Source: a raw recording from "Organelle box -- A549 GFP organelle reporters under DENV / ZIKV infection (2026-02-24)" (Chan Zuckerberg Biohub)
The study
Live A549 human lung adenocarcinoma cells, each well carrying one GFP-tagged organelle marker, were imaged in 3D every 6 h on a spinning-disk confocal, either uninfected (two replicate wells) or infected with Dengue or Zika virus.

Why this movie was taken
It is one of nine Zika-well (D4) fields with this marker; Dengue and uninfected fields were filmed for comparison. It was not chosen for what it shows and may be uneventful. Left: GFP-tagged ATG101, a marker for autophagosome formation sites, as a maximum projection that may not span the cells' whole depth, shown with gamma 0.7 and fixed contrast; the brightest parts can saturate. Right: label-free phase of the same field, one plane. Scale 0.352 µm per pixel. Only 4 frames, at 0, 6, 12 and 18 h after the first; filming began a few hours after virus was added (exact time and dose not given). No channel shows which cells are infected. Cells can move, divide or detach unseen between frames. Bleaching, drift and focus were not corrected. Fields of one well may overlap and are not independent replicates.

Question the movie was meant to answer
Do the amount and distribution of the ATG101 signal, and the cells' shape and number, change over 18 h in a Zika-infected well, and if so how?

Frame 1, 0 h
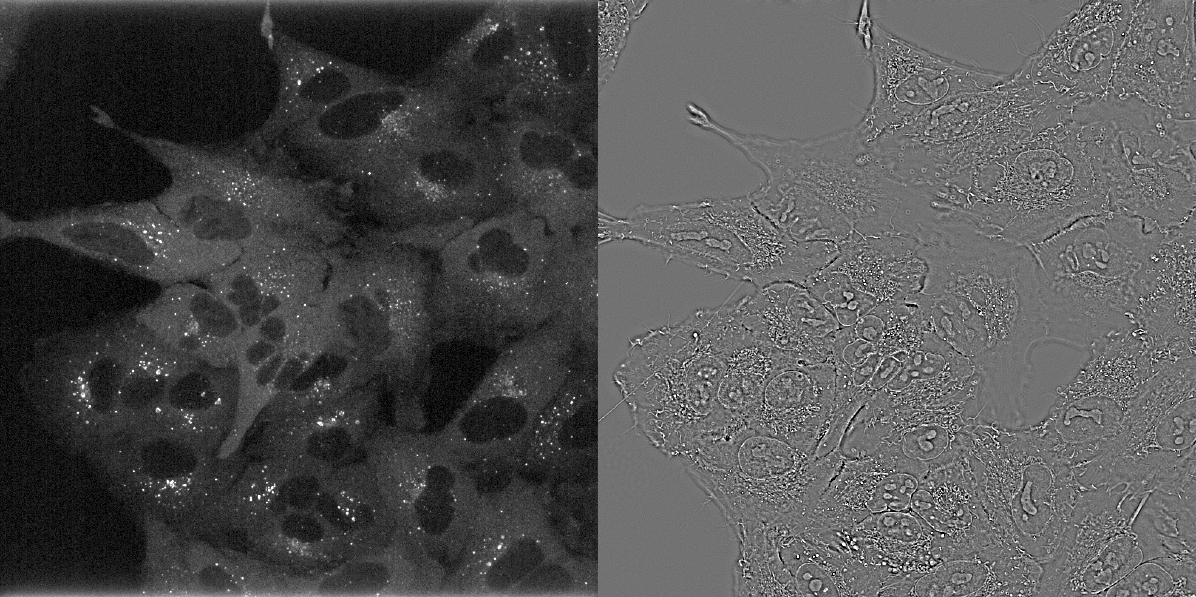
These A549 lung epithelial cells carry GFP-tagged ATG101, a subunit of the ULK1 complex with ULK1, ATG13 and FIP200. In other cells, nutrient-activated mTORC1 restrains this complex; when that restraint lifts, it gathers on ER-associated membranes and starts autophagosomes, so a diffuse cytosolic pool condenses into short-lived puncta. Zika virus replicates on remodelled ER, and work in other cells shows it can both induce autophagy and disable parts of it, such as ER-phagy. The experiment asks whether infection shifts ATG101 between these pools, and whether cells change shape or die.

At this first time point, a few hours after virus was added, the cells look healthy: they are flat and spread in a nearly continuous sheet with nucleoli visible in phase, and those bordering open substrate extend tapered processes. Most ATG101 is diffuse in the cytoplasm and low in the nuclei, with puncta clustered beside many nuclei and varying from cell to cell. This fits basal autophagy, although the largest, brightest granules could be lysosomes or autofluorescent material. One central area holds many small or lobed nuclear profiles, probably from faulty division in this aneuploid line rather than from virus. Nothing here identifies which cells are infected.

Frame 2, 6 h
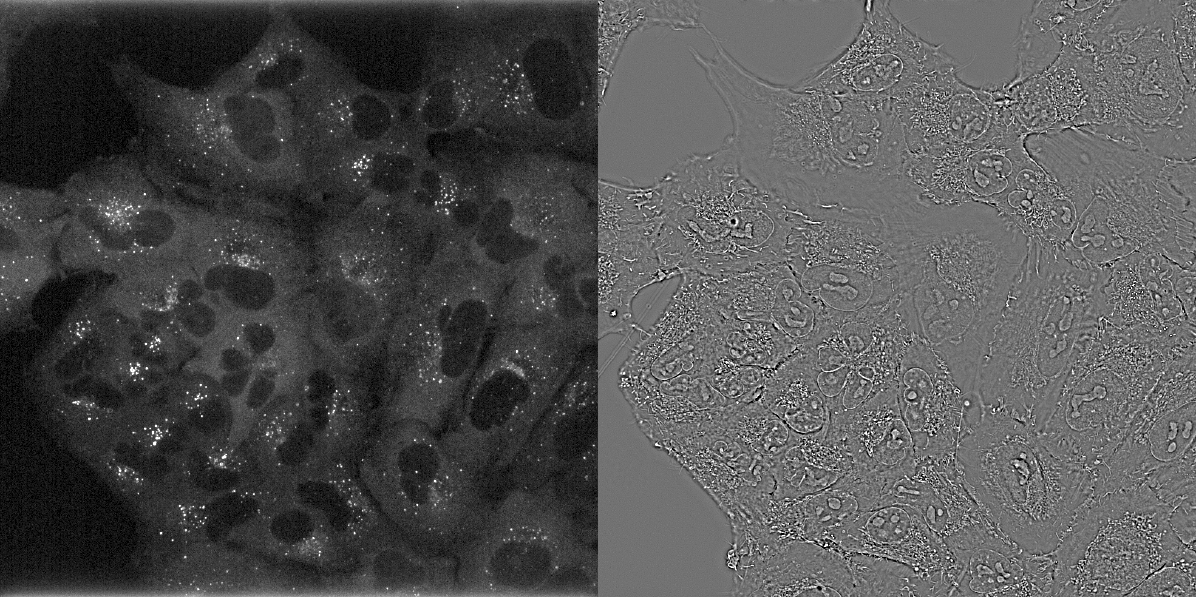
The epithelial sheet is rearranging and packing more tightly, with no sign of a virus-induced collapse. The cell-free gap between neighbours has closed, and the cells at the upper free edge have changed their outlines and replaced some tapered processes with broader margins. Nuclei are more crowded at the lower-left edge, through migration, division or both. I see no rounded or shrunken cells. In the centre, several small nuclei now point like petals toward one granular, organelle-rich patch of cytoplasm; if this is the group seen at 0 h, one multinucleate cell has gathered its nuclei around a shared centre.

ATG101 remains mostly diffuse, but in several cells its puncta now form tighter clusters beside the nucleus. The clearest is a dense patch of fine puncta in a nuclear indentation, probably near the centrosome and Golgi. Dynein-driven gathering of late endosomes, lysosomes or autophagic membranes could produce this, as could more initiation sites on perinuclear ER, where Zika replicates in other cells. Crowding or cell exchange could also explain it, so neither infection nor greater autophagic flux is established.

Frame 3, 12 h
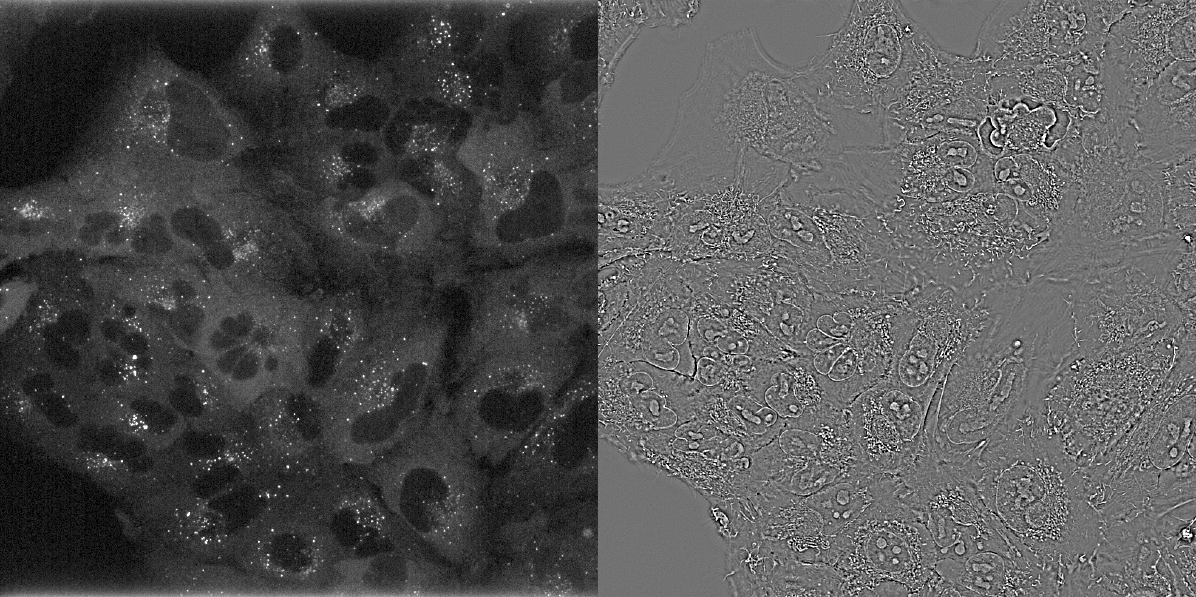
The sheet is still alive and remodelling, and its ATG101 shows no sustained move into denser clusters. Several crowded cells near the lower-left edge have dimmer, less compact clusters and more faint puncta, so the 6 h tightening looks like cell-to-cell variation; transport, turnover, focus or bleaching could explain it. In other cells, such as the large one at the upper free edge, puncta now partly encircle a rounded zone beside an indented nucleus. Infected astrocytoma cells condense ER into a juxtanuclear, often toroidal viroplasm that makes the nucleus bean-shaped (PMC8699624). That could be starting here, but a crowded centrosome-Golgi region would look similar.

In the central multinucleate cell, at least five nuclear lobes now form a tighter rosette beside a rounded, granule-rimmed cytoplasmic zone. Dynein and clustered centrosomes gather nuclei in other syncytia, and a growing central organelle mass could also shape them.

In the upper right, one cell has developed smooth, phase-lucent, GFP-poor pockets with a thick scalloped boundary, curving around its organelles and ATG101 puncta. Vacuolation is the likeliest reading, though local retraction or overlap with a neighbour is possible. Zika can cause vacuoles in other cells, but one unmarked cell cannot establish that.

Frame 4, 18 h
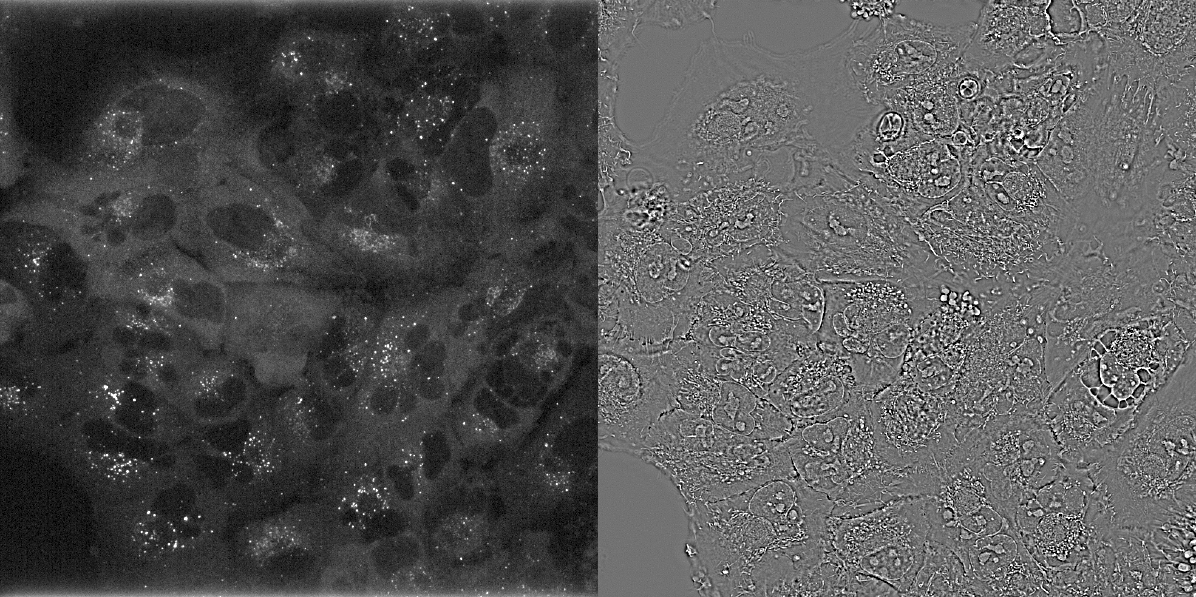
Some cells are now becoming vacuolated or dying, while the sheet as a whole survives. At the right, one cell holds a ring of smooth-walled, GFP-poor vacuoles several micrometres wide, enclosing both its nucleus and a granular zone with its ATG101 puncta; the cell at this place had none at 12 h. ER-derived vacuoles form in Zika-infected cells (PMC6971992), but swollen endolysosomes or general stress would look similar. Refractile round bodies and granular clumps now sit among the upper cells and elsewhere, probably apoptotic fragments or detached debris. This supports injury in the scalloped upper-right cell, without showing that virus caused it.

ATG101 is still mostly diffuse, but in several cells its puncta now ring a dimmer rounded core that indents the nucleus. In the large upper-edge cell the ring is about 10 µm across, and phase shows a finely textured core with a granular rim. This fits autophagic or lysosomal membranes displaced around a centrosomal organelle mass, or around a Zika viroplasm; without a viral or ER marker I cannot choose. Puncta are slightly brighter in several lower cells.

The central multinucleate cell probably persists: phase still shows several nuclei around an enlarged cytoplasmic zone. Their GFP-poor outlines have faded, either because cytoplasm overlies them or because nuclear exclusion has weakened.

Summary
ATG101 belongs to the ULK1 complex, which in other cells gathers from the cytosol onto ER-associated membranes to start autophagosomes; cytosolic and punctate GFP therefore approximate its idle and recruited pools. Zika replicates on ER and can alter autophagy there.

At 0 h the A549 cells formed a flat, healthy sheet with diffuse ATG101 and variable puncta near nuclei. By 6 h they had closed an internal gap and packed more tightly, several held compact juxtanuclear clusters, and small nuclei in the centre had turned toward a shared focus. By 12 h the lower-left clusters had loosened, so that tightening was not sustained, while puncta in some other cells began to encircle a rounded zone beside an indented nucleus. One upper-right cell gained scalloped, GFP-poor pockets. At 18 h several cells had ATG101 puncta ringing a dimmer core, a different cell at the right held a ring of vacuoles, and refractile bodies and granular clumps, probably from dying or detached cells, lay among living neighbours. The movie thus shows a surviving epithelium with uneven ATG101 placement, late juxtanuclear reorganisation and local injury.

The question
The movie answers this partly. The amount of ATG101 shows no clear shift: typical cell brightness stayed level, and detected bright puncta rose from about 490 to 600 by 6 h, then little further, while the cells' cover of the substrate grew from about 83 to 95% over 18 h. Three uninfected fields showed puncta counts falling in one and rising in two, so this rise is not specific to Zika, and haze, focus and saturation limit it. Distribution changed within cells, with clusters at 6 h and rings around juxtanuclear zones by 18 h. Most cells kept a spread shape; vacuoles and fragments were clearest at 18 h. Migration, division and multinucleate cells prevent a secure count. Large vacuoles like these were not seen in the three uninfected fields, but another Zika field already had a vacuolated cell at its first frame. Multinucleate cells and indented nuclei also occur without virus, and small blebs and vacuoles appear there. With no infection label and only a few fields compared by eye, attribution to Zika remains open.

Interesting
First, ATG101 puncta ring a dimmer zone that indents the nucleus in several cells by 18 h, about 10 µm across in the clearest. I am confident of the arrangement, not of its cause. A Zika viroplasm, often toroidal with a bean-shaped nucleus beside it (PMC8699624), fits; so does an enlarged centrosome-Golgi region. Staining for double-stranded RNA or viral envelope, calnexin, Golgi and LAMP1, with blinded scoring against uninfected wells, would separate them.

Second, the right-hand cell at 18 h holds GFP-excluding vacuoles around its nucleus and ATG101 puncta. I am confident of vacuolation, but not of its source: swollen ER would fit a Zika effect, swollen endolysosomes a general one. ER and LAMP1 markers with viral antigen would tell.

Third, the central small nuclei were grouped at 0 h, radial by 6 h, a rosette at 12 h and probably still around an enlarged cytoplasmic zone at 18 h. They could be one multinucleate cell or a lobed nucleus, pulled inward by dynein or shaped by a growing organelle mass. I am moderately sure of continuity. Imaging every few minutes with membrane, DNA and centrosome labels, with and without dynein inhibition, would test this.

